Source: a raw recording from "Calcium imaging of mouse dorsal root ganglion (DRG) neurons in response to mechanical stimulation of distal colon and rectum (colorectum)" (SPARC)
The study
The authors record mouse dorsal root ganglia (DRGs, T12 to S1) ex vivo, still connected to the distal colon and rectum, in 32–34°C Krebs solution. They stimulate the colorectum by distension (15 and 60 mmHg), mucosal shear (20-30 ml/min) and chemicals, to learn which sensory neurons respond and where they lie.

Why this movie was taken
It is one of many recordings made to survey neurons ganglion by ganglion, not chosen for what it shows. It films the T12 DRG of a 13.5-week male, saline group; the file name indicates mucosal shear (fluid flow along the colorectal lining). VGLUT2 sensory neurons express GCaMP6f (brighter when calcium rises). Only a small share of a ganglion's neurons serve the colon. Top: widefield fluorescence, reduced in size. Bottom: the same field aligned, each spot's rise over baseline relative to its surroundings (black none, white 4%), lightly smoothed; it hides field-wide changes, and movement, focus shifts or debris can light it up. Rings or crescents there are probably dust. 172 frames, 0 to 29.2 s, one kept in 14 of 2400, so brief events can be missed. Stimulus onset times and scale are not recorded.

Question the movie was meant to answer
Do any neurons in this ganglion change their calcium signal during mucosal shear, and if so, which and when?

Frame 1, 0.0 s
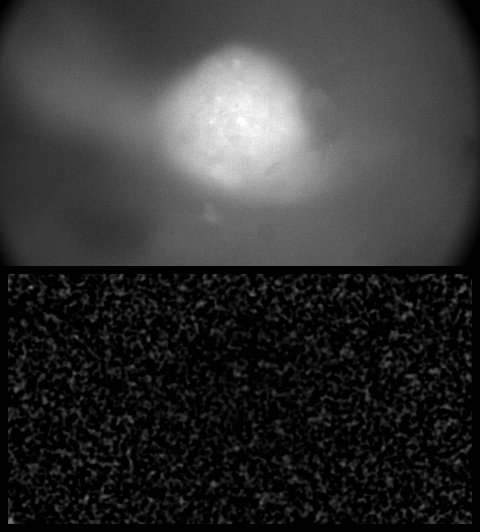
The T12 ganglion is a packed cluster of sensory neuron cell bodies, glowing because its VGLUT2 neurons carry GCaMP6f; the paler band leaving one side is probably the spinal root or nerve that holds their axons. Each neuron is pseudounipolar: one branch runs to the periphery, for a few of them the colorectal wall, and the other enters the spinal cord. When fluid shears the mucosa, mechanically gated channels in sensitive endings should depolarise them. Spikes then travel toward the cord and can invade the cell body, where voltage-gated channels admit calcium and GCaMP6f brightens within a fraction of a second, fading more slowly. The soma therefore serves as a remote readout of what the gut ending feels. T12 lies at the upper edge of the ganglia surveyed, so few responders, or none, would be unsurprising.

At this moment no neuron stands out as active. A few cell bodies look brighter than the diffuse glow, but none shows a matching rise over baseline; they probably express more indicator, lie shallower or hold more resting calcium. The rise map has only fine speckle, no stronger over the ganglion than over empty bath, as expected from camera noise. Whether shear has begun cannot be told.

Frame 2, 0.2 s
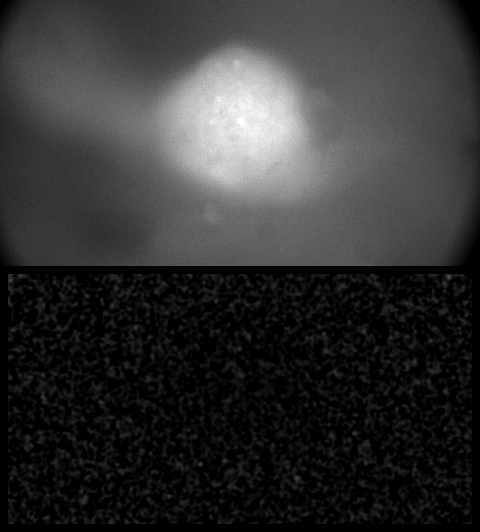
The ganglion's neurons stay quiet over these 0.2 s: no cell body gains calcium relative to its neighbours, and the brighter somata near the ganglion's centre look the same as before. That steadiness fits the earlier reading that they differ in indicator level, depth or resting calcium rather than in firing. The rise map has only become fainter everywhere, over bath and ganglion alike, which is a drop in noise and not neurons falling silent together.

The interval is long enough for a burst of spikes to have started lifting GCaMP6f in a soma, so a strongly driven neuron would probably have begun to show. A single spike in a deep cell could still be lost beneath the out-of-focus glow of the tissue above it. The silence therefore says little about shear sensitivity, since fluid flow may not yet have begun.

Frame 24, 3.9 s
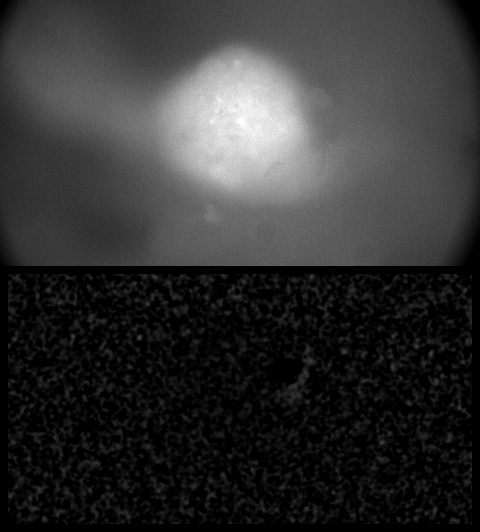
No neuron has clearly fired: across these 3.7 s the somata near the ganglion's centre keep their brightness, and none gains a compact, cell-shaped rise. The one organised change is a faint arc along the ganglion's flank opposite the nerve or root. It shows weakly at 2.0 s, is lost by 2.7 s, and returns at 3.9 s beside a patch that has dimmed.

A soma filling with calcium should brighten as a rounded spot and fade smoothly. An arc that follows the tissue margin, paired with a neighbouring loss, fits better with the ganglion's edge or its loose connective tissue shifting slightly, so that bright tissue covers what was dimmer. The pale tissue beside that flank also looks slightly different, which supports this. Bath flow or a tug through the attached nerves could do it, perhaps even the start of shear, but that is a guess. A weak response in a neuron under the arc cannot be excluded.

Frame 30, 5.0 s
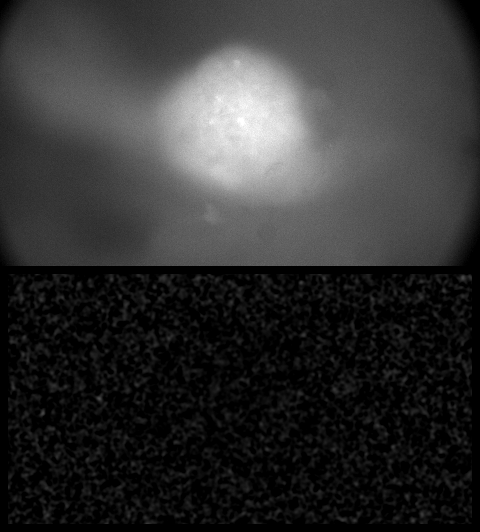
The ganglion's neurons remain quiet, and the arc on the flank away from the nerve or root now looks even less like firing. Most of it is gone within about 0.2 s, thin traces change shape along the margin, a faint patch returns at 4.6 s, and by 5.0 s nothing there rises above the speckle. Calcium in a large sensory soma must be pumped out or taken up by mitochondria and ER, and GCaMP6f must then release it, so a response usually fades over several tenths of a second or longer while keeping the cell's outline. A signal that flickers and moves along an edge fits tissue rocking and settling back, which supports the earlier reading.

The central somata stay in place and in focus, and none gains a cell-shaped rise, so what moves is mainly the margin and not the cell bodies being watched. Either shear has not begun, or it is not strongly driving any neuron visible here.

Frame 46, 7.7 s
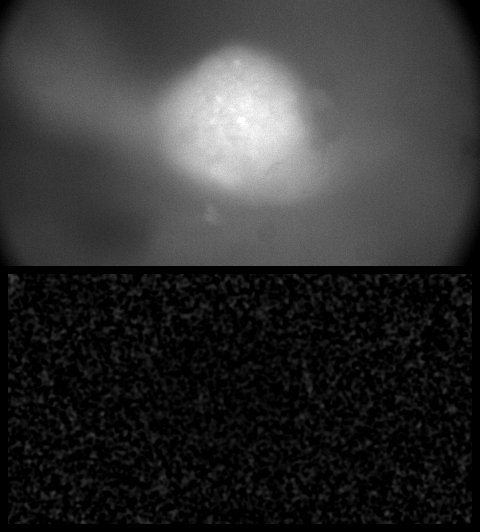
The ganglion's neurons stay quiet for another 2.7 s, while its edge begins to rock repeatedly. From 5.8 to 6.1 s a diffuse patch brightens just inside the flank away from the nerve or root, strongest near 6.0 s, and is lost by about 6.3 s. A short streak then appears along the margin itself: a trace at 6.5 s, clear at 7.2 s, absent by 7.5 s and back more weakly at 7.7 s. A small neuron under the diffuse patch cannot be ruled out, but it lasts only about 0.4 s, has no cell outline and gives way to a thin line running with the edge, which is what a border swinging first one way and then the other would produce.

The central somata hold their brightness and focus and show no rise. The pale tissue just outside the flank is softer at 7.7 s, so the movement is probably partly in depth. If shear is already running, any colonic afferents here are either below their firing threshold, too deep to see, or absent from this focal plane.

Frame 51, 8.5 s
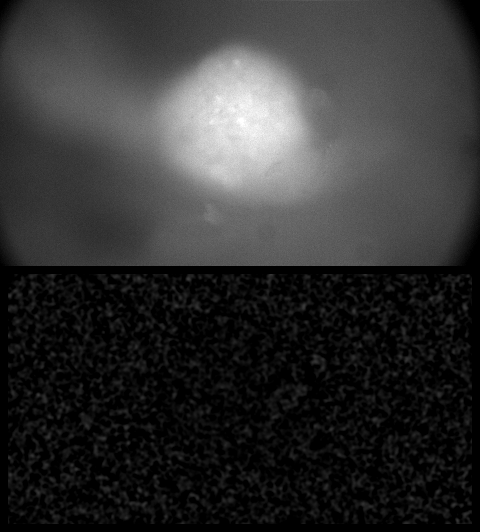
The ganglion is still being nudged rather than answering the gut: no neuron shows a convincing calcium rise in these 0.8 s. The margin away from the nerve or root brightens as a narrow streak at 8.2 and 8.4 s, at about the same place as before. By 8.5 s it is gone, leaving a weak patch just inside the edge and a faint curve over the pale rounded tissue outside. GCaMP6f in a loaded soma would not be expected to vanish that quickly or change outline, whereas an edge swinging to and fro would do both. This streak follows those at 7.2 and 7.7 s by a little over half a second, so the movement may be rhythmic.

The pale tissue outside the edge is crisper at 8.5 s, when the streak is absent, so the flank has probably moved slightly in depth as well. With no heartbeat or breathing ex vivo, bath perfusion, pulses in the fluid lines or a tug from the attached colon are likelier causes. The central somata keep their focus and show no rise, so any shear now under way is not visibly driving them.

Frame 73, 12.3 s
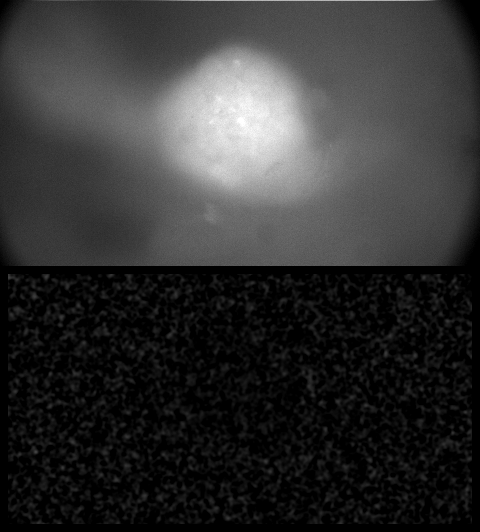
The ganglion's edge now rocks with a regular beat, while no neuron gives a convincing calcium response over these 3.8 s. The narrow streak on the flank away from the nerve or root returns at about 8.9, 9.4, 10.1, 10.6, 11.1, 11.7 and 12.3 s, each time in the same place and gone again within one to three tenths of a second. Between some of these beats, near 9.2 s, a weak patch shows just inside the edge, and the pale tissue outside is soft when the streak is present, as at 12.3 s, and crisp when it is absent.

That is one flank swinging sideways and in depth about once every 0.6 s, although a faster beat could look like this at the frame spacing kept here. A neuron firing bursts at that pace would probably not clear its calcium fully between them, nor would it pull the neighbouring tissue in and out of focus. A mechanical source such as fluid flow or the perfusion is therefore likelier, and it might even be the shear itself, which is a guess. The central somata show no rise, leaving shear unanswered by any neuron clearly visible.

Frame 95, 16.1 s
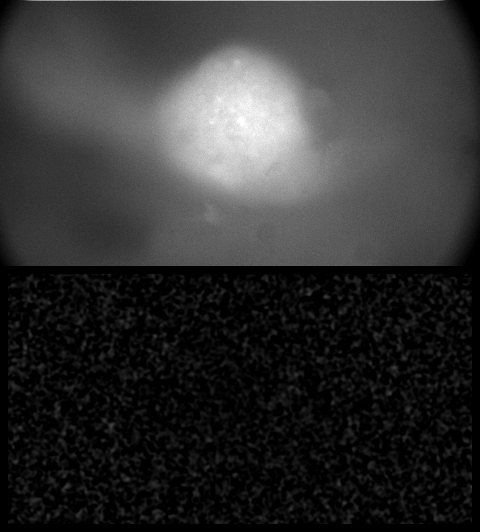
The ganglion's neurons remain quiet for another 3.8 s, and none of the central somata gains a rounded calcium rise, while the edge keeps rocking at the same pace. The thin streak on the flank away from the nerve or root returns near 12.8, 13.4, 14.0, 14.6, 15.2 and 15.7 s, strongest at 15.2 s, and fades between beats. By 16.1 s it is gone and the pale tissue beside that flank is crisper, the same opposition of streak and focus as before, so each beat still carries the edge sideways and in depth.

The length of the silence now adds something. In other recordings, slowly adapting gut afferents keep firing while a stimulus lasts, and closely spaced spikes let calcium build up in the soma. Such a neuron should probably have stood out here if it were in focus and strongly driven. A mucosal afferent may give only a brief burst to light stroking [PMC6288476], so a few spikes could still be missed, and shear may not yet have begun.

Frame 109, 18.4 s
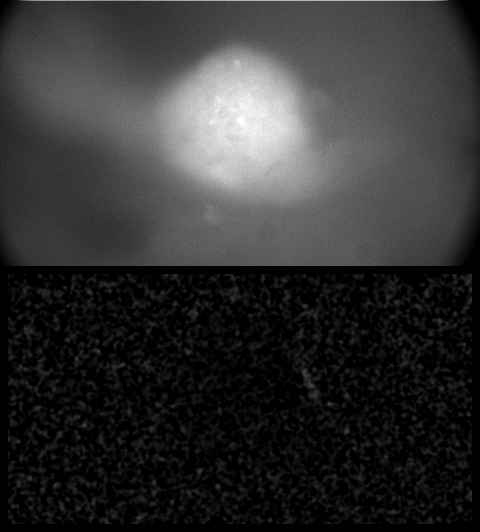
One small spot in the ganglion may now be starting to gain calcium, while its edge continues to rock. Below the bright central somata, a soma-sized patch begins to climb at about 17 s and is roughly 0.4% above its surroundings by 18.4 s. The rise is too faint to stand clear of the speckle in single frames and shows only when several are averaged. It does not beat with the edge, and it lies well inside the packed cell bodies, so a deep or out-of-focus neuron is possible.

The thin streak on the flank away from the nerve or root is present at 16.4, 16.9, 17.6, 18.3 and 18.4 s and lost between, keeping a beat of about 0.6 s; the pale tissue outside is softer with the streak than without it. A small spot just outside the margin is already up at 16.2 s, before the streak, so it does not simply share the rocking. A regular mechanical source, perhaps fluid flow or perfusion, fits the streak best. The bright central somata show no rounded rise, so shear sensitivity remains undemonstrated.

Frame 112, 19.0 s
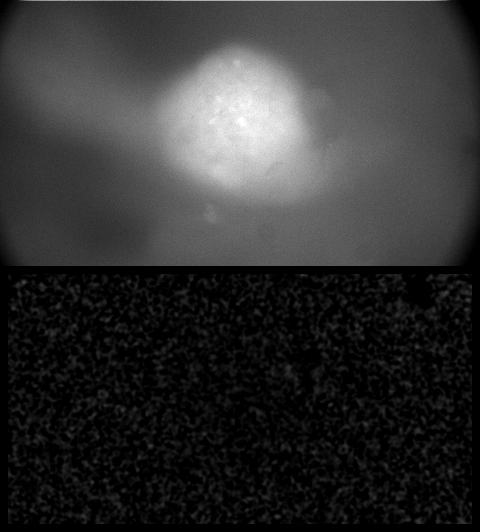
The soma-sized patch below the central somata keeps rising, now about 0.6% above its surroundings and just visible from 18.8 s, while the ganglion's margin swings the other way. The streak on the flank away from the nerve or root is gone by 18.6 s and does not return on its beat; by 19.0 s much the same place has fallen below its surroundings, with a faint patch on each side. A soma clearing calcium should fade back to rest, and could drop below baseline only if it had been active before. A bright edge moving to and fro would produce a gain and then a loss at one spot, which supports movement there.

The patch below the somata behaves differently: it stays in place and only climbs, without a paired loss beside it. That suits a cell body loading calcium slowly, though it is still very weak. A dark patch entering over the bath far from the ganglion, where no neurons lie, is probably something drifting through the light path. The bright central somata gain no rounded rise, so there is still no clear response to shear.

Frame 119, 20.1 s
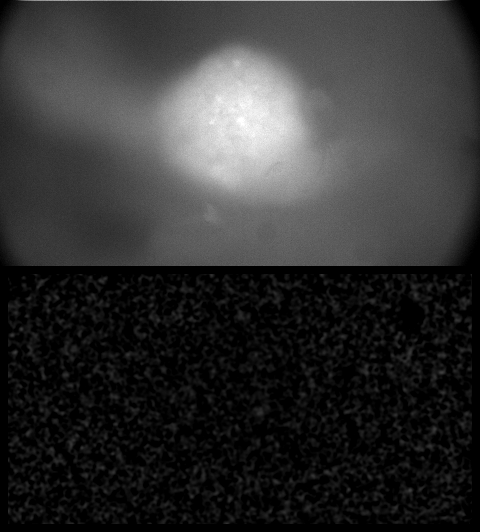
A candidate responder has emerged: the small rounded patch below the bright central somata rises further through this interval, to about 0.8% above its surroundings, and is visible in nearly every kept frame from 19.3 to 20.1 s. It keeps one place and is about the size of a cell body. Having climbed since about 17 s, it would fit a deep or out-of-focus soma whose spikes add calcium faster than pumps remove it. The rise is slow and small, however, and in a related study a response was counted only when the signal rose 3% within 200 ms [PMC6513768], so it is not yet a convincing one.

The ganglion's edge makes one slower swing over the same second. A streak just inside the dimmed margin and a weaker patch just outside it strengthen from 19.3 s and persist to 19.8 s, and by 20.0 s all are lost together. A gain, a loss and a gain side by side fit a displaced border returning to place. The candidate outlasts that swing, so the swing alone does not explain it. The other somata show no rise.

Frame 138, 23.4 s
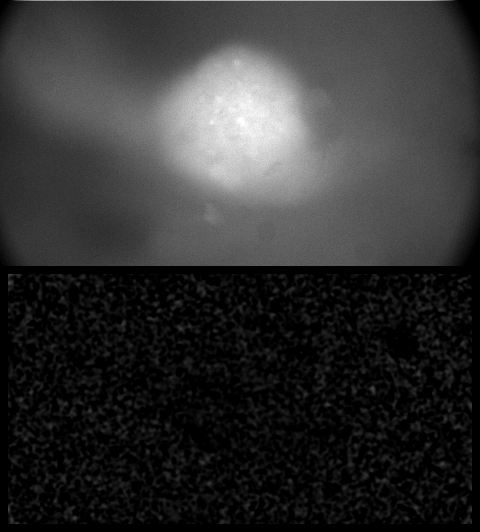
The ganglion's one candidate responder reaches its peak and then fades slowly. The small rounded patch below the bright central somata is strongest from about 20.3 to 21.3 s, 0.8 to 0.9% above its surroundings. It falls to roughly half that by 22 s, lingers near 22.7 s, and is close to the speckle by 23.4 s. It stays in one place throughout. A rise and fall over several seconds would fit a deep or blurred soma that fired at a low rate and then cleared its calcium, with out-of-focus glow from the packed cells diluting the signal. It could also be a small local change in tissue thickness or depth, because no cell outline brightens in the raw view.

The margin away from the nerve or root shows no clear streak, so its rocking has stopped or become too small to see. That makes movement a poorer explanation for the patch, although the peak came soon after the rocking ended. The bright central somata show no rise. There is therefore one weak candidate, no strongly driven neuron, and no known stimulus onset to tie it to shear.

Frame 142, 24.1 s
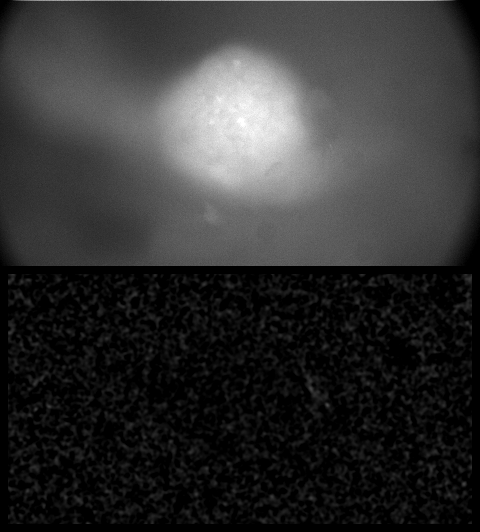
The ganglion's edge moves again after nearly four seconds of stillness, and its neurons give no new calcium response. Along the flank away from the nerve or root, the margin is quiet to 23.6 s and shows at most a trace at 23.7 s. The thin streak is back by 23.9 s and remains at 24.1 s, now with a small spot at its lower end, just outside the edge. The pale tissue there is softer at 24.1 s than at 23.4 s, the same pairing of streak and blur as in the earlier beats, so a shift in depth explains both better than a soma loading calcium.

A steady beat that ran for about twelve seconds, stopped at 18.4 s and is now followed by a lone movement suggests a source that was switched on and off, such as flow through the colon, rather than a pump that never stops; this is a guess. Spontaneous colonic contractions are less likely if the bath held nifedipine, as in a related preparation [PMC6513768]. The candidate patch below the central somata flickers weakly near 23.7 s, well below its earlier peak, and is fading.

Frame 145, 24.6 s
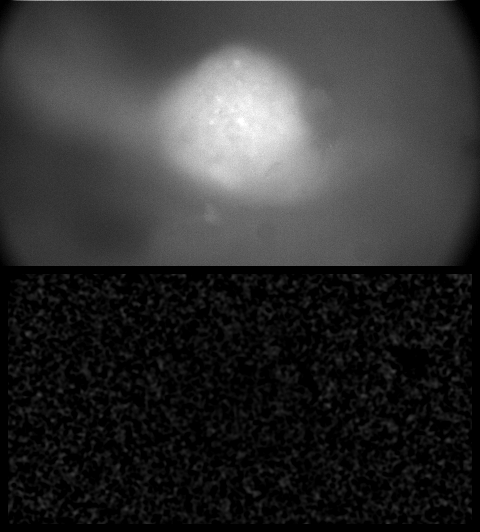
The ganglion's edge swings back within half a second, and no neuron shows a convincing calcium rise. The thin streak on the flank away from the nerve or root is gone by 24.2 s, leaving a weak patch just inside the margin and the small spot just outside. By 24.4 to 24.6 s a narrow stretch of that margin has dipped below its surroundings, while the pale tissue beside it has become crisper. This repeats the gain-then-loss seen near 19 s, and again the sharper focus comes without the streak. A soma pumping out calcium would more likely fade over several tenths of a second in its own outline, so a border moving sideways and in depth remains the better account.

The central somata look as sharp as before and none gains a rounded rise. The patch below them stays lost in the speckle, so shear still has no visible responder here.

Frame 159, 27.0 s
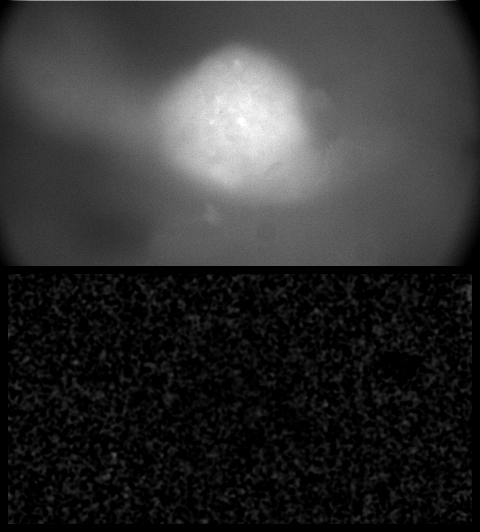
The candidate neuron below the bright central somata brightens a second time, weakly, while the other somata stay quiet. The small rounded patch is near its resting level at 24.9 s, rises to about 0.6% above its surroundings by 25.6 to 26.0 s, and is still up at 27.0 s, in the same place as before. A second hump at one fixed point suits a cell firing again better than it suits debris passing through. It is smaller than the first and has no cell outline in the raw view, so it stays unconfirmed. The streak on the flank away from the nerve or root does not return, so this hump comes while the edge is almost still.

The small spot just outside that margin is clearest from 25.4 to 25.8 s and is still faint at 27.0 s. It has crept slowly toward the ganglion since well before this interval, whereas a soma keeps its place, so it is probably a fleck or loose fibre in the pale tissue. Another spot, beyond the ganglion's lower margin, appears near 25.8 s and slides outward, which marks it as drifting debris. The bright central somata hold steady, and shear still has no convincing responder.

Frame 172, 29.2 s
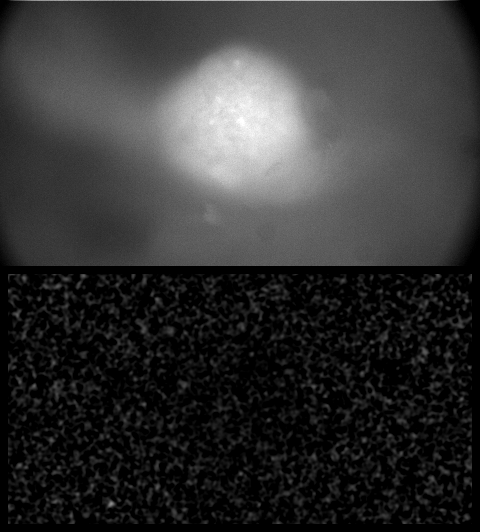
The T12 neurons end the recording close to where they began. The candidate patch below the central somata, still up at 27.0 s, falls back by about 27.7 s and is near its resting level at the end, as a soma that had stopped firing would be. The bright central somata hold their brightness and none gains a rounded calcium rise. The flank away from the nerve or root shows no clear streak, so the edge's rocking is too small to see. A bright spot sliding steadily through the bath beyond the ganglion sharpens from about 27.8 s; a soma stays put, so this is drifting debris. The speckle strengthens everywhere at 29.2 s, bath included, as it did at 0.0 s, probably because smoothing has fewer frames to average at the ends.

The movie therefore shows no strongly driven neuron, and one weak candidate that rose twice and returned to rest. Any other colonic afferents here may be insensitive to this shear, out of focus, or firing too briefly to catch, and without a known onset neither the candidate nor the silence can be tied to the stimulus.

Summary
Colonic sensory neurons keep some of their cell bodies in ganglia such as T12. When flow shears the gut lining, sensitive endings should fire; spikes reaching the soma admit calcium, and GCaMP6f brightens. Here the packed somata glow throughout, and a few near the centre stay bright without a matching rise, probably through indicator level, depth or resting calcium.

From 0.0 to 29.2 s no soma gives a strong calcium response. One soma-sized patch below the central somata rises slowly from about 17 s, peaks near 0.8 to 0.9% at 20.3 to 21.3 s, fades by about 23.4 s, and rises again to about 0.6% from 25.4 to 27.2 s. It stays in one place and is the largest sustained rise inside the ganglion. Separately, the flank away from the nerve or root rocks: an arc at 2.0 and 3.9 s, then a thin streak about every 0.6 s from 6.5 to 18.4 s, a slower swing to 19.8 s, stillness, and one more movement at 23.9 to 24.6 s. The streak tracks blurring of nearby tissue, so it is motion and probably not firing.

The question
No neuron can be named as a confirmed shear responder. The patch below the central somata is the one candidate, active from about 17 to 23 s and 25.4 to 27.2 s. It is weak and slow, far short of the 3% within 200 ms used as a criterion in a related study [PMC6513768], and shear onset is unknown, so it cannot be tied to the stimulus. The bright central somata do not change. The preparation could report a response: in the recording of the same field during probable distension, one soma near the flank away from the nerve rose more than 4% in two pulses about a second apart, yet that soma stays flat here. A sparse result is expected. Splanchnic colon afferents have somata in T10 to L1, and in mouse splanchnic nerve few are mucosal and none muscular-mucosal [PMC6288476]; tracing from the distal colon labels only scattered cells at T10 to T12 [PMC11263295]. Deep cells are blurred and brief events may fall between kept frames, so the movie cannot show that T12 lacks shear-sensitive neurons.

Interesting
1. The candidate patch rises twice at a fixed point. It could be a deep soma firing slowly; confidence is low to moderate, because no cell outline brightens and a local depth change remains possible. It shows nothing in the same field's distension recording. Test: analyse all 2400 frames, refocus there, repeat timed shear, and retrogradely label colonic neurons.

2. The ganglion's edge rocks with a regular beat for about twelve seconds, then stops. I am confident of movement and unsure of its cause; a faster beat could look like 0.6 s at this frame spacing. Flow through the colon, switched on and off, is one guess. However, the shear recording from another focal layer of this animal's T12 ganglion shows no such beat, and the distension recording shows only slower movement. Test: log the flow valve with the camera, film colon and ganglion together, and stop perfusion.

3. One soma answers probable distension but not this recording. It may be a stretch-sensitive afferent indifferent to shear, or shear may not have reached its ending; I am moderately sure of the contrast and unsure of the class. Test: alternate timed distension and shear several times in the same focal plane, then apply high potassium to confirm that the other visible somata can respond.

